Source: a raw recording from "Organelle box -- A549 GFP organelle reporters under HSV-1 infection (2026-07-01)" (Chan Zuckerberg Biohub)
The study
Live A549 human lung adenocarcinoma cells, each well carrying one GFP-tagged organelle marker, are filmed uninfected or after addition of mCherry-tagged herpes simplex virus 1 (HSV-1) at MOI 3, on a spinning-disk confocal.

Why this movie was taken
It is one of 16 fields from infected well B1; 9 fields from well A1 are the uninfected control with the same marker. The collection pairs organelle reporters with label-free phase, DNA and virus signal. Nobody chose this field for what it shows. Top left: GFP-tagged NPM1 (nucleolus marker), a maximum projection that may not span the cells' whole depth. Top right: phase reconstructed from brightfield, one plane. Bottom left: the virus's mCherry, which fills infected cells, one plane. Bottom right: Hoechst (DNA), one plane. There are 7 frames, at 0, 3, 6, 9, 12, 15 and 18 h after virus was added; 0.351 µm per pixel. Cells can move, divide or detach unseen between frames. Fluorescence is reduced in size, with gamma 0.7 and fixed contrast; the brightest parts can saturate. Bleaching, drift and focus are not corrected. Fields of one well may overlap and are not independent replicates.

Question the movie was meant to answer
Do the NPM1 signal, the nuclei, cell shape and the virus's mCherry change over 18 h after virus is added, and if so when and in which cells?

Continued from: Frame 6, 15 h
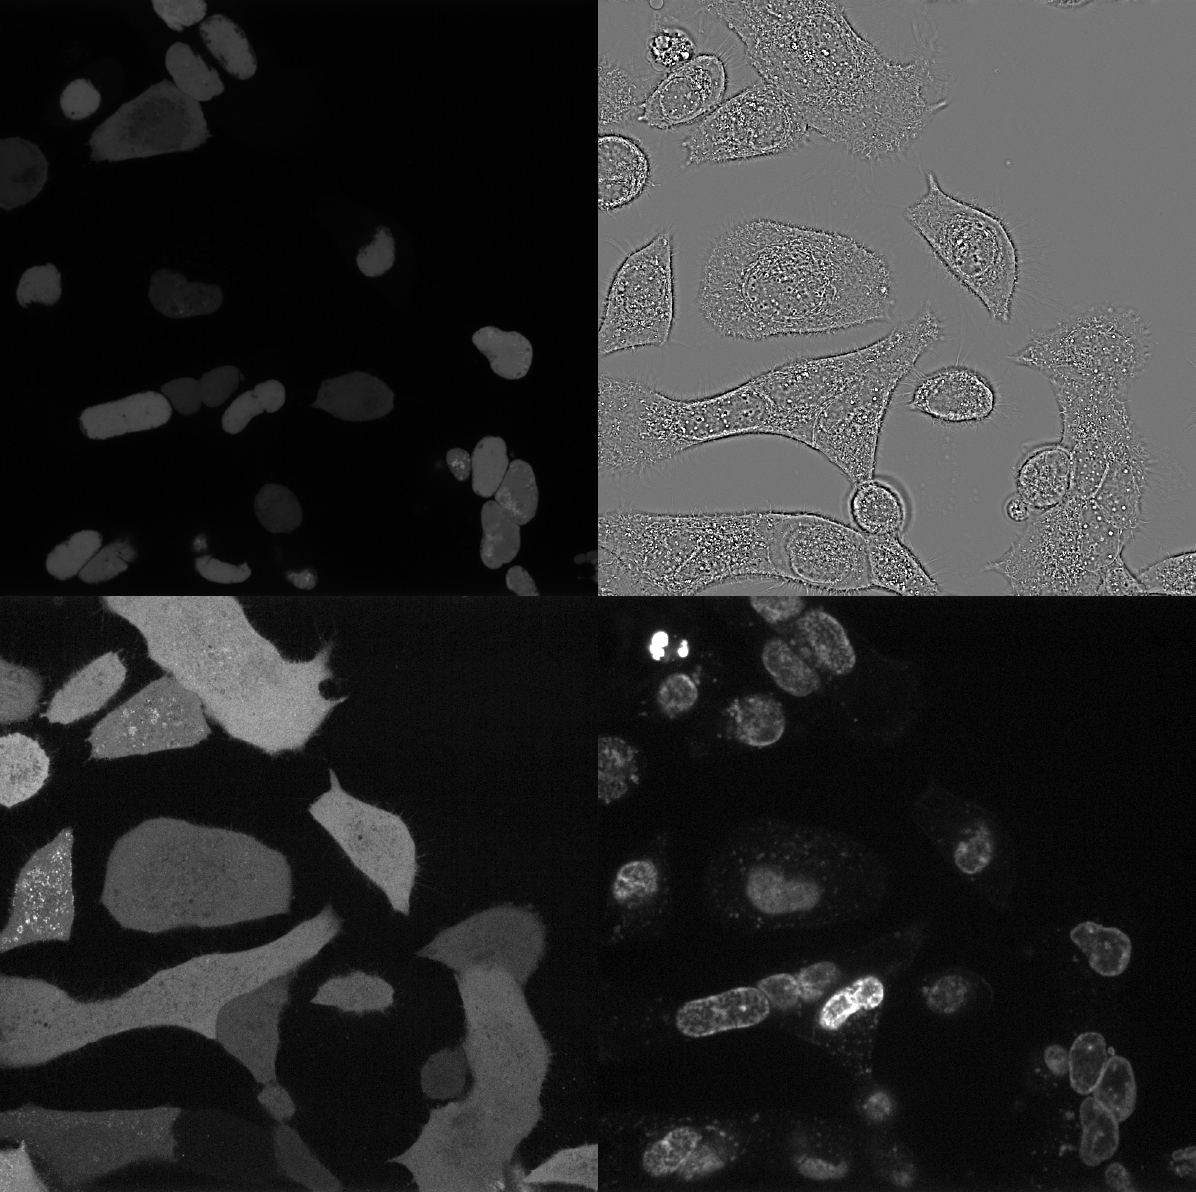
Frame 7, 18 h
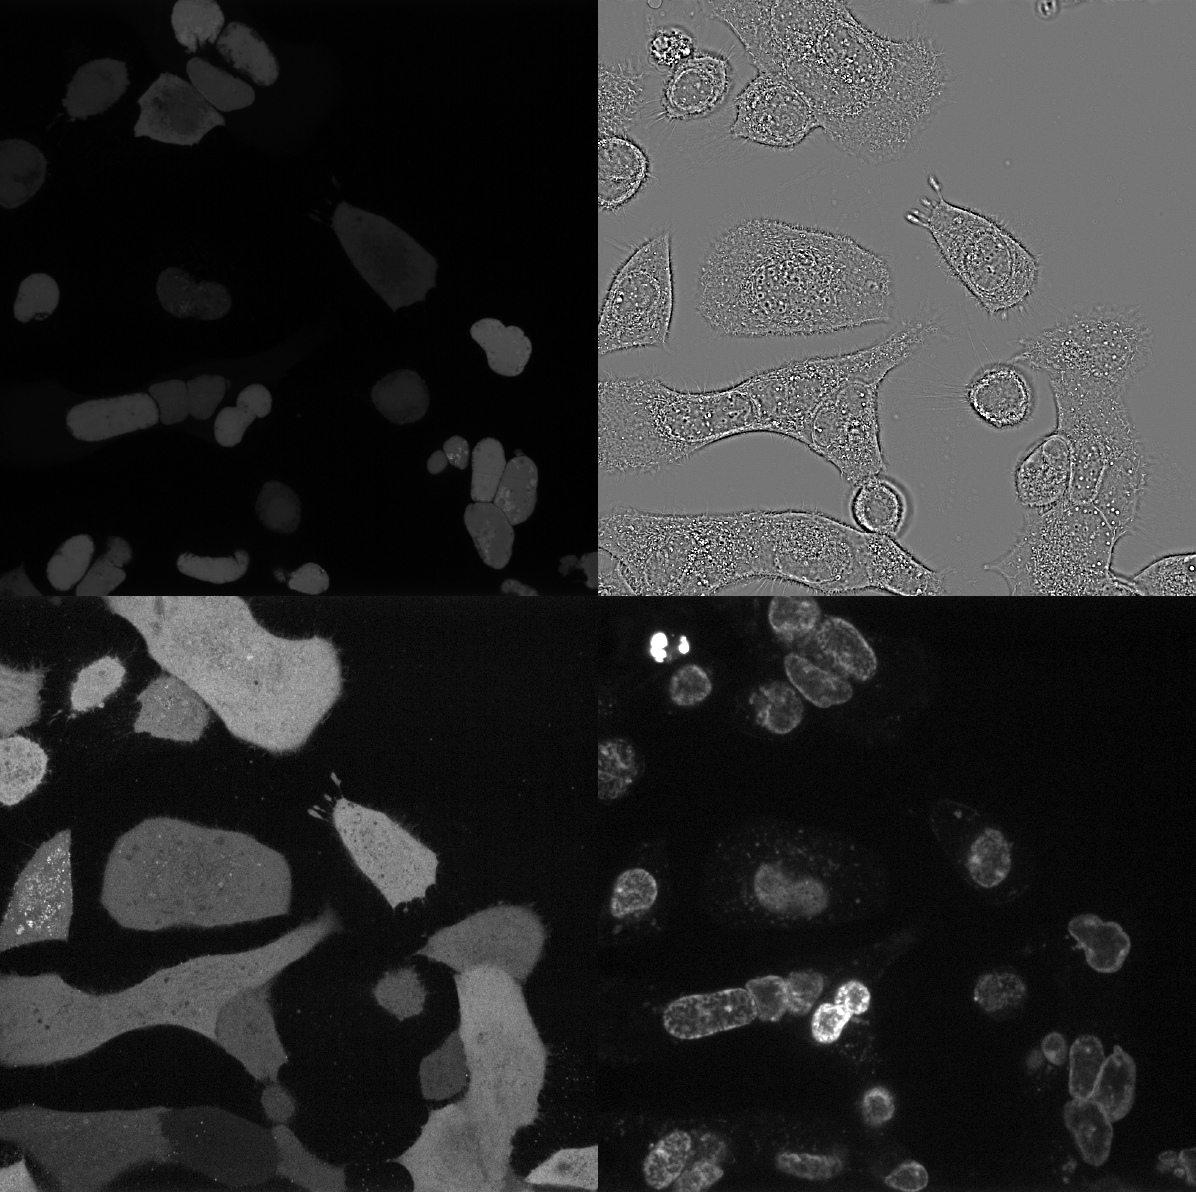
Late infection keeps dismantling nuclear containment. In the upper-right cell, NPM1 was confined to part of the nucleus at 15 h and now fills the whole body, even the beaded tips left behind as the cell retracts. The small upper-left cell, with only a trace outside its nucleus at 15 h, makes the same switch. Both still hold mCherry and a distinct Hoechst-stained nucleus, so soluble nuclear protein probably escapes through a leaky envelope, or is no longer retained, while chromatin stays inside and the plasma membrane remains closed.

Fainter NPM1 now appears in the cytoplasm of the long body, and slightly more in that of the large top cell, although their nuclei stay brighter, so escape can be partial. Neither newly leaking cell had conspicuous mCherry puncta, while the punctate left-edge cell still retains NPM1, again separating the two changes.

The slender cell that leaked by 15 h has rounded up, whereas the central cell stays spread. The strongly Hoechst-stained nucleus remains two-lobed, as it has been since 6 h, now with marginated chromatin and even NPM1, and the lower-right nuclei keep small NPM1 remnants. In two uninfected fields at this time, 76 of 77 nuclei still hold distinct nucleoli, mCherry is absent and the layer has filled in, which makes virus the likely cause of the nucleolar loss here.

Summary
HSV-1 takes over the nucleus, and these A549 cells reach the visible stages asynchronously. At 0 h most concentrate GFP-NPM1 in nucleoli and mCherry is at background. By 3 h NPM1 is even in about a quarter of measurable nuclei, and some cells retract. mCherry first rises at 6 h, then strongly by 9 h in the upper and left cells, where chromatin forms rims around dark interiors. Expanding viral replication compartments probably push host DNA outward [PMC6832731] and disrupt nucleolar organisation, but no viral DNA marker shows them. By 12 h the lower-right cluster expresses clearly and keeps only nucleolar remnants. From 12 to 18 h, NPM1 fills the cell body in successive cells that retain Hoechst-stained nuclei and mCherry, suggesting that nuclear containment fails before the plasma membrane ruptures. Rounding is partly reversible: the central cell rounds by 6 h and is broadly spread by 15 h. One upper-left cell, apparently apoptotic at 6 h, keeps condensed DNA fragments throughout.

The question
Yes, all four change. Even-NPM1 nuclei rise from none of 20 at 0 h to 6 of 22 at 3 h, half at 9 h and nearly all at 15–18 h; spread through the cell body begins by 12 h in a subset. Chromatin margination appears at 6 h in the upper-right cell and is widespread at 9 h, though later nuclei vary. Cells retract from 3 h, and some respread. mCherry appears at 6 h in upper and left cells, 9 h faintly in the lower-right cluster and one lower-left cell, and 12–15 h in the latest cells. A second infected field follows the same course, with fewer nuclei affected at 3 h. In two uninfected fields nucleoli persist (76 of 77 nuclei at 18 h), mCherry stays at background and the layer fills in, so virus is the likely cause, although each condition is a single well. Three-hour sampling and focus changes limit timing.

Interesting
1. NPM1 spreads through the cell largely within one 3-h interval (upper-right cell, 15–18 h) while chromatin stays nuclear. In the uninfected cells followed, diffuse NPM1 accompanied condensed chromosomes or the aftermath of division, but the leaking infected cells keep interphase-like nuclei. This could mean envelope leakage or altered import and export; I am confident in the redistribution, not the mechanism. Faster imaging with lamin and NLS-tagged reporters of different sizes could separate these.

2. Nucleolar dispersal precedes detectable mCherry in some cells, including late lower cells. The uninfected fields argue against light or dye stress. Early viral proteins could cause it, and UL24 disperses NPM1 in other work [PMC3019417]; reporter delay may exaggerate the gap. Confidence is moderate. UV-inactivated virus, viral DNA synthesis inhibitors and ICP4 staining would test this.

3. Several nuclei share nearly level mCherry in the long body, large top cell and part of the lower-right cluster. Phase showed separate cells at 3 h (long body) and 6 h (cluster), and unfused neighbours differ by clear steps. Viral fusion is the leading reading, but the long body's nuclei keep different NPM1 levels, and pre-existing multinucleation or tight apposition remains possible. Confidence is low to moderate. Membrane labelling, mixing of two differently coloured cell populations, and gB-fusion inhibition would discriminate.

